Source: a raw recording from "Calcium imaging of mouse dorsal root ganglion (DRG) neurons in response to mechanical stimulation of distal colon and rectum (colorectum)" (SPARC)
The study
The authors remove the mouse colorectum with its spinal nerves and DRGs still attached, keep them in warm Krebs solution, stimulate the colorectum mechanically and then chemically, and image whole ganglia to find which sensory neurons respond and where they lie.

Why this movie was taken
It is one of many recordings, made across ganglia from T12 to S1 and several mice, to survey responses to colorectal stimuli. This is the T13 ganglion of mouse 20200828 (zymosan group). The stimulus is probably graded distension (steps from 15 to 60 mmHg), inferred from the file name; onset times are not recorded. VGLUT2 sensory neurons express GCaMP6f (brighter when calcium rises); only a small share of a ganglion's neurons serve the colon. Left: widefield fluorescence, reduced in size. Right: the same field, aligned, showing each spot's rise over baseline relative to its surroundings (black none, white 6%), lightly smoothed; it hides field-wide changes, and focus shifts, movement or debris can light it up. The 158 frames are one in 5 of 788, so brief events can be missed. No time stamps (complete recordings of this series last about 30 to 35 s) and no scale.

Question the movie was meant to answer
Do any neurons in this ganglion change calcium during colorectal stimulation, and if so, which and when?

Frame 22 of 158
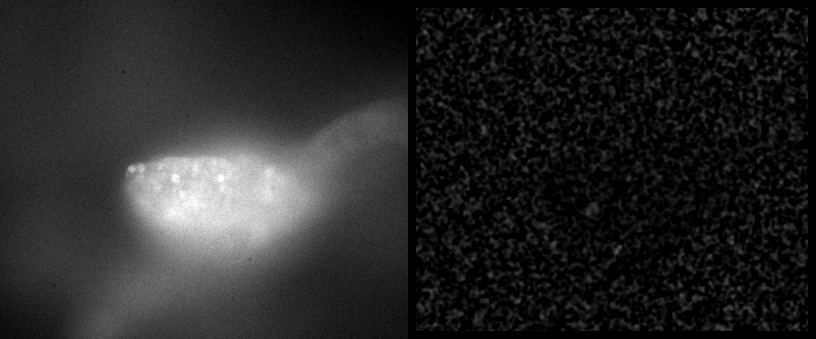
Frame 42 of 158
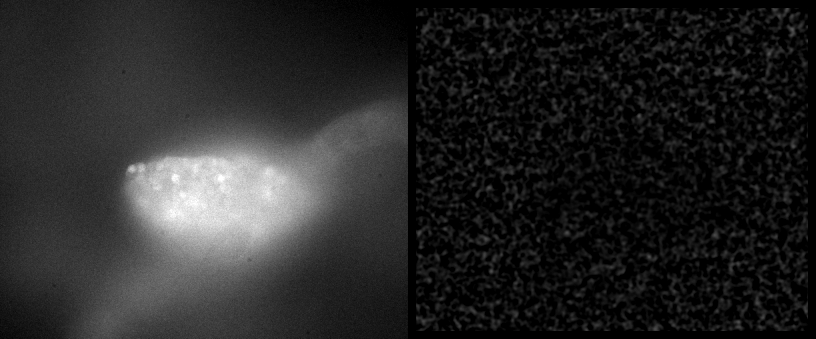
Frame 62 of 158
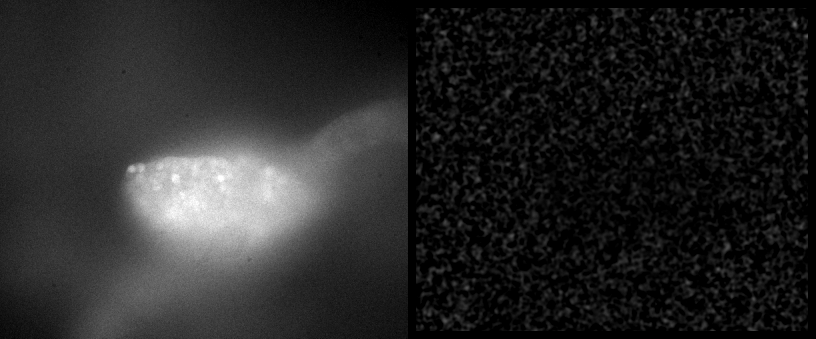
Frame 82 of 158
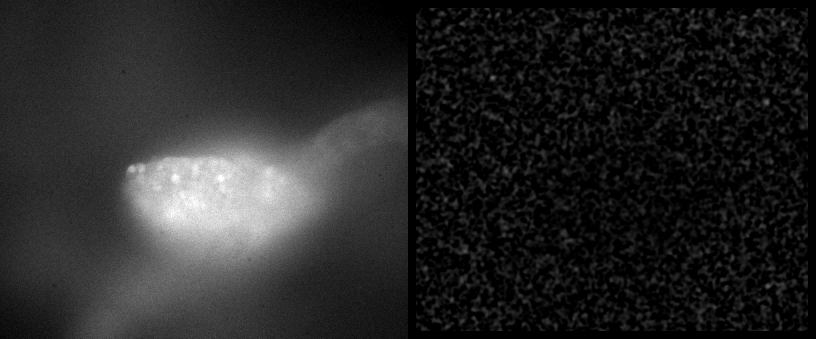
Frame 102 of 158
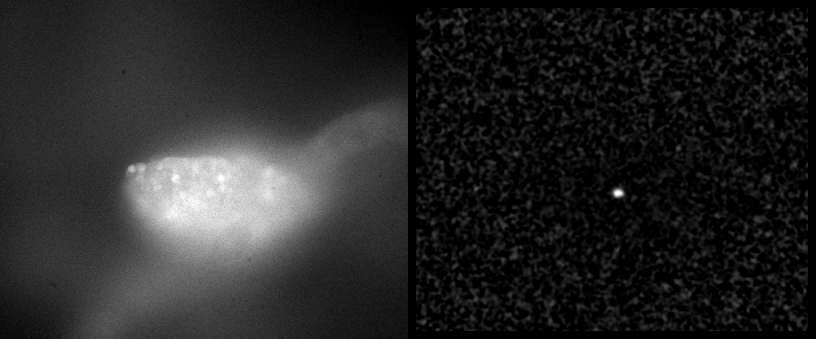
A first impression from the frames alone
A single T13 neuron fires six separate, irregular bursts and returns to baseline between them, which does not match a pressure staircase. Seen: calcium rises begin near frames 6, 38, 55, 70, 97 and 134, with peaks of about 5, 2, 4, 3, 9 and 4%, centred on the same spot. Frames 30, 90, 122 and 158 are quiet. Established: a pressure-coding, slowly adapting colonic afferent should hold calcium raised during steady stretch and fire more at higher steps. Inference: six unequal events, with the largest fifth, fit ongoing bursting or input from brief gut-wall movements better than a read-out of graded distension. This matters for the survey, because a scoring rule of 'any rise during the stimulus' would count this cell as a distension responder. The event at frames 38 to 42 is the least certain.

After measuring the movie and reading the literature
One sensory neuron brightens six separate times
One nerve cell in a mouse spinal sensory ganglion brightened six separate times in one recording, three times weakly and three times more strongly, but nothing in the movie can show whether the gut stimulus drove it.

The tests that would settle the cause could not be run: there is no valve log, stimulus-free recording, nerve block or full-rate trace. What follows concerns one cell in one movie.

Seen: one neuron near the middle of this T13 ganglion brightens six times. In the raw panel, onsets are at frames 6, 38, 55, 70, 97 and 134, with peaks of 5.0, 2.05, 3.2, 2.6, 8.2 and 4.75% over quiet noise of 0.43%. All six centre on one spot. Up to 300 other spots do not share the trace; motion and defocus are uncorrelated with it; the brightness drop at frame 62 includes the background. The three small events are weaker evidence: in single maps they barely exceed the best noise peak (4.7-5.0 against 4.2-4.4). Processing and frame skipping could not have created the events, but skipping can merge spikes.

'Six bursts' is not shown. Opening jumps are similar (2.1-3.0%), and integrated sizes are 8.6, 2.3, 3.6, 3.4, 22.7 and 7.7%. Three unit-like events and three short trains is the simplest reading. Against it, the jumps are at or below the 3-3.5% that the group gives for single spikes, and a stricter deconvolution removed the small events.

Whether this 'does not match a pressure staircase' cannot be told. No event fills a step: 6 of 6 are shorter than the 23-25 frame steps in a named distension movie. That argues against tonic coding only if distension reached the gut. A tonic standard also suits T13 poorly, since splanchnic afferents often adapt faster. Three of six onsets (6, 38, 70) share the 32-frame step spacing of that movie; three (55, 97, 134) do not. The match has p 0.03-0.10 by step matching, 0.015 by a period chosen after the fact, and 0.24 if the clock is rescaled.

The ganglion moves only 0.35 px, against 0.9-2.6 px in two of two named distension movies, but a presumed distension movie moves just 0.23 px, so stillness proves nothing.

The cell was seen again in 0 of 1 other movie of this ganglion, at another focal plane. Separate events in some other cell were clear in 1 of 5 movies.

Nearest known: PMC11017743, spontaneous transients in mouse L4 ganglion neurons, tested with lidocaine. What remains new is one T13 example of unknown cause. My judgement: neuronal, about 95%; unlocked firing, about 50%; phasic response, about 28%; gut movement, about 13%. Responders are best scored against the valve log.

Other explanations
A. Phasic read-out of the staircase, about 28%. FOR: in L2 distend1 the ganglion is displaced in steps from about frames 9, 41, 73 and 106; 3 of 6 onsets here share the 32-frame spacing (Rayleigh R 0.62, p 0.015, period chosen after the fact). Thoracolumbar (splanchnic) afferents adapt faster than pelvic ones, or rapidly. AGAINST: matching 3 of 4 steps has p 0.10 with a free start, 0.03 within 4 frames, post hoc. If the clock scales as 158/175, p is 0.24. The largest event begins before the expected fourth step. The clock is unknown, so this test cannot decide.
B. Brief gut-wall or fluid movement, about 13%. Not testable: no gut signal. The weak periodic ganglion motion is not clearly phase-linked to onsets (R 0.45, 6 events).
C. Motion, focus, dust or lamp artefact, under 3%. AGAINST: checks.
D. Tonic pressure coding, under 5%. AGAINST: 6 of 6 events (about 5-18 frames) are shorter than the 23-25 frame steps of L2 distend1. FOR it remaining possible: if no distension reached the gut, this cell was never tested.
E. A neuron not serving the colon, or firing caused by excision; it overlaps 1 and is untested.

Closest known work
Nearest: PMC11017743 (passages opened): spontaneous calcium transients in mouse L4 ganglion neurons in vivo, including some in controls, mostly stopped by nerve lidocaine after inflammation. Same: intermittent transients without a stimulus. Differs: somatic ganglion, GCaMP6s, in vivo, and with the lidocaine test that is missing here.
PMC7991386 (passages opened): same laboratory method, ganglia and distension. Differs: reports response classes, not unlocked firing in the passages read.
PMC6513768 (passages opened): same method in L5-S1; single spikes usually above 3%, back to baseline in 1-2 s; a few spikes to a seconds-long threshold stimulus. Differs: no T13.
PMC6288476 (review, passages opened): splanchnic muscular afferents adapt faster than pelvic; mesenteric (splanchnic) afferents often adapt rapidly.
Left as new: only one T13 example in this preparation, with its cause unknown.

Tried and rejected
- Dust motion as a record of tissue motion: clear specks do not move. A first registration returned NaN; one script crashed and was rerun.
- The cell in Lyr1_2: nothing above noise; the active Lyr1 cell (y174, x165) is a different one.
- Whether Lyr1 and Lyr2 were simultaneous: same dust, different bleaching, flicker correlation -0.03, but the same periodic motion frequency. Probably sequential, not proven.
- Locking to periodic motion: none clear.
- Deconvolution: the result for small events depends on the penalty, so spike counts are not claimed.
- Step locking: p 0.015, 0.03, 0.10 or 0.24 depending on the assumptions. Not decisive. Mean signal in shifted step windows was not graded with pressure at any lag tried.
- Could sampling or processing have produced it? The right panel is smoothed and background-subtracted, but the events are in the raw left panel. Keeping 1 frame in 5 cannot create them, but can merge spikes, miss brief events, blur onsets and make opening jumps look alike.

